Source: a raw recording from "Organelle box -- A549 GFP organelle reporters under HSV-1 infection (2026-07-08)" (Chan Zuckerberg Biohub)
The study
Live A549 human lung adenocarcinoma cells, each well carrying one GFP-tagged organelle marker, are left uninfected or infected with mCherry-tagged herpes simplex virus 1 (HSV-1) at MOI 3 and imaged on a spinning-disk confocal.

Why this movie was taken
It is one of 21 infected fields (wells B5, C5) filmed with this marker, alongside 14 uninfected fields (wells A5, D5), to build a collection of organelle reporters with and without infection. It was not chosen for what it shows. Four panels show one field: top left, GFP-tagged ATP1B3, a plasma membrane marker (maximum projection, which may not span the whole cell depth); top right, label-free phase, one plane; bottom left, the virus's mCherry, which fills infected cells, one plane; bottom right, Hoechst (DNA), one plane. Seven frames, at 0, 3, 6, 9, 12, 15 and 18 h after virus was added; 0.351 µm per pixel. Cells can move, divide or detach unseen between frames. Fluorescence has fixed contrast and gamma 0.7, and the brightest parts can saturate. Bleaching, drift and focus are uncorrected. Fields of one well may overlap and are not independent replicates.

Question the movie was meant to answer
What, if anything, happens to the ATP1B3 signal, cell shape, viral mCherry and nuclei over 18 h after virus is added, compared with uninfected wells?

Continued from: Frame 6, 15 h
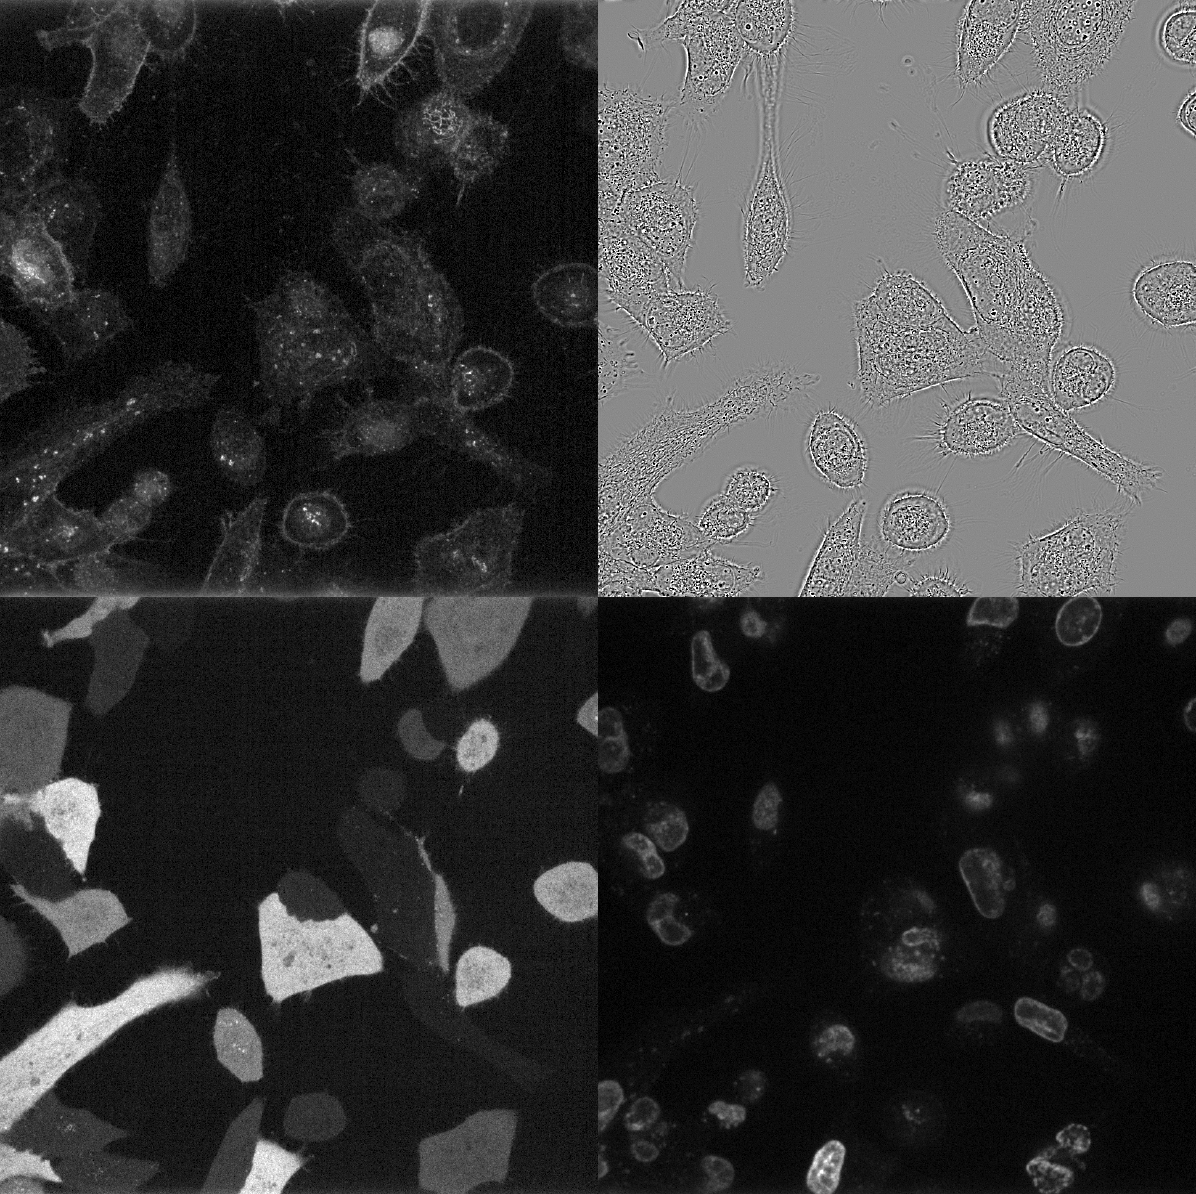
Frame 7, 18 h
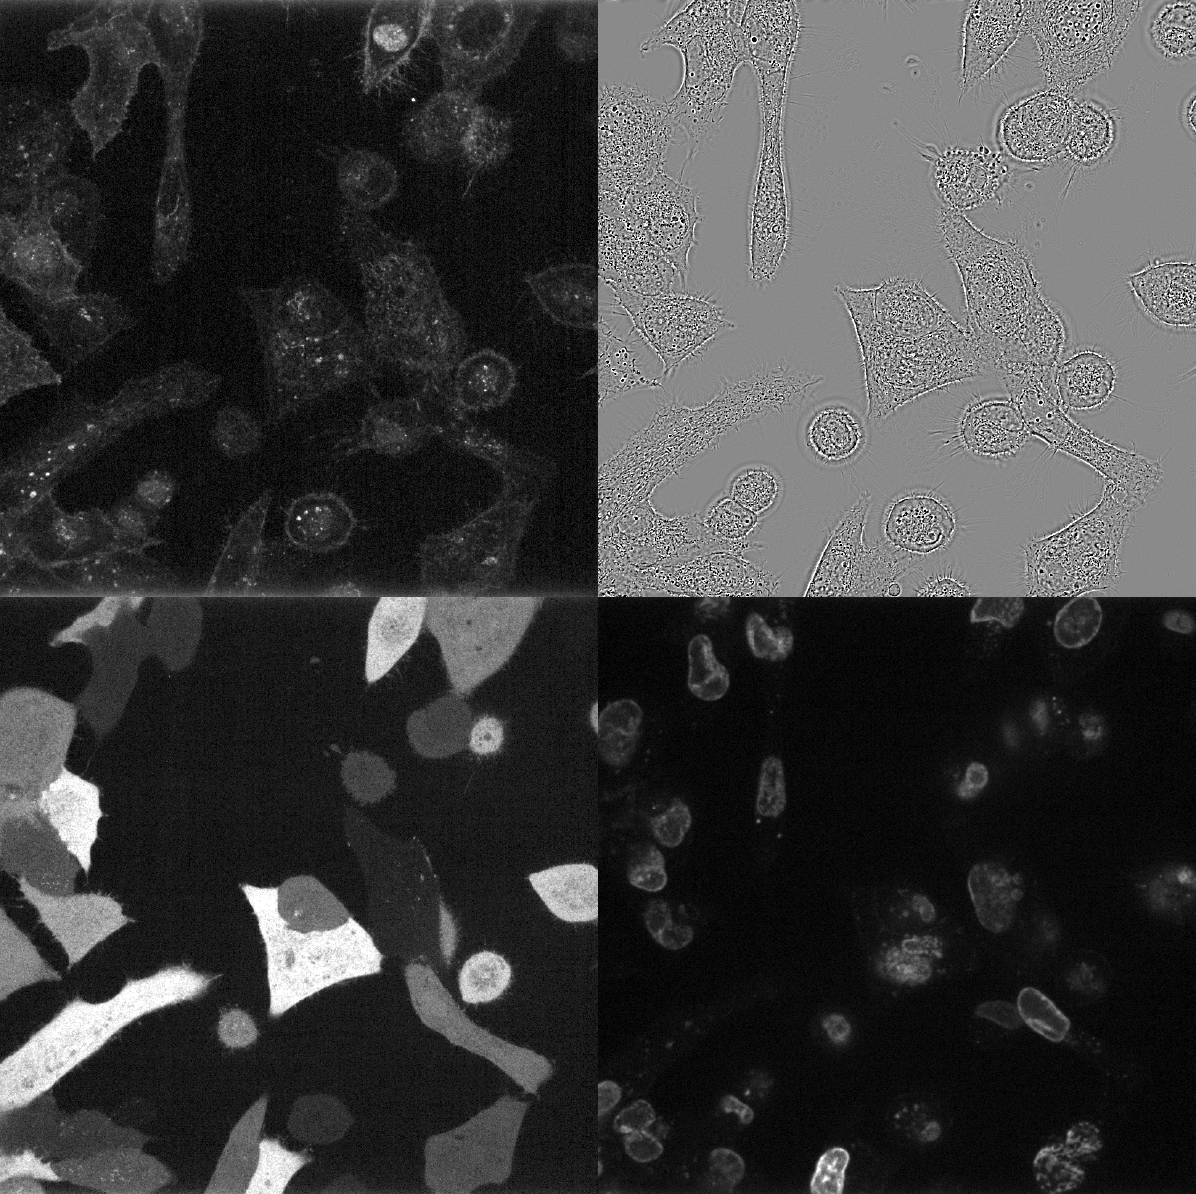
By 18 h slower-starting cells are catching up in viral gene expression. The arm-like cell climbs from barely detectable to moderate mCherry, and the cell in the polygon's notch brightens, while the brightest cells reach display saturation. The arm-like cell's nucleus already had a smooth Hoechst rim when its reporter was faint, which suggests nuclear remodelling preceded strong reporter expression; uninfected nuclei viewed alongside lack such hollow rims. In the lower polygonal infected cell, chromatin breaks further into specks, suggesting advanced remodelling or early death.

Infected cells still change shape in both directions: an oval one rounds up, while a rounded one tapers. The teardrop cell lengthens into a club, with no clear mCherry. One of the two mitotic daughters now glows faintly with mCherry and the other does not, so virus is expressed in at least one.

ATP1B3 still marks edges, but the rounded cell's meshwork disperses and several perinuclear clusters dim. Since 0 h its signal per cell-covered area has fallen about 70%, against roughly 10 to 30% in four uninfected fields, so bleaching alone can't explain the loss; altered trafficking or viral host shutoff could. Cells cover about 60% of the field while uninfected sheets have closed, tying the retraction to the infected wells. Most cells remain attached, with no obvious mass lysis.

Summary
HSV-1 expresses and replicates its genome in the host nucleus, and mCherry reports viral gene expression. ATP1B3, the Na,K-ATPase β3 subunit, travels from ER and Golgi to the plasma membrane, where it marks edges and contacts. At 0 h the A549 cells form a patchy sheet with textured nuclei. By 3 h contacts loosen, and by 6 h many cells are rounded or spindle-shaped, mostly before mCherry is detectable; cells fall from about 84% of the field to 67% at 6 h and 60% at 18 h. Three cells show faint mCherry at 6 h, about 15 at 9 h and most by 12 h. Levels rise unevenly through 18 h, probably reflecting genome dose, cell state and start time. From 9 h, infected nuclei increasingly show hollowed chromatin or smooth Hoechst rims, consistent with viral replication compartments. ATP1B3 loses its straight contact lines but persists at cell rims and retraction fibres, while its overall signal fades and internal puncta, streaks and meshworks come and go. Cells still change shape at 18 h, mostly attached.

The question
Viral expression is clear: mCherry is absent from cell bodies at 0 and 3 h, faint at 6 h, widespread from 9 h and strongest at 18 h; four uninfected fields (wells A5, D5) never show it. Cells lose contacts and retract here, though some later respread, whereas the uninfected sheets grow from 71–88% to 98–100% cover. An infected field in well B5 shrinks as this one does, from 89% to 65%, but starts later. Chromatin becomes hollow or rimmed in many infected nuclei (9 to 18 h) but not in the uninfected nuclei viewed; rounding also puts some nuclei out of focus. ATP1B3 per cell-covered area falls about 70% here and about 65% in B5, against roughly 10 to 30% in uninfected fields, while remaining at edges. Bleaching is therefore a minor part. Contact lines also fade somewhat without virus. The club-shaped cell dims without clear mCherry, so it may be infected below detection or affected indirectly. With two wells per condition and unknown mock treatment, the changes go with infected wells, but their mechanism is unproven.

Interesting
1. Retraction largely precedes detectable mCherry. Uninfected fields spread over the same hours, so early viral proteins, incoming virions or something in the inoculum could weaken adhesion. The order is clear; the cause is uncertain. Compare mock, UV-inactivated and live virus with frequent imaging and immediate-early protein staining.

2. The cell with condensed chromatin at 6 h divides into two daughters by 9 h. They never spread, stay free of clear mCherry through 15 h, and only one glows faintly at 18 h. In another HSV-1 study, 70% of dividing cells showed no additional viral gene expression after mitosis (PMC5676043), so division may have delayed expression, or the daughters may be failing. One mitosis makes this weak. Use a cell-cycle reporter, a caspase dye and viral genome labelling.

3. One cell at the upper edge, strongly mCherry-positive by 18 h, gathers ATP1B3 beside its nucleus from 12 h into a compact body about 10 µm across at 18 h. Trapped Golgi or endosomal cargo, or a viral assembly site, could explain it. The accumulation is clear, its identity is not. Stain for TGN46, an endosomal marker and viral glycoproteins in confocal stacks.

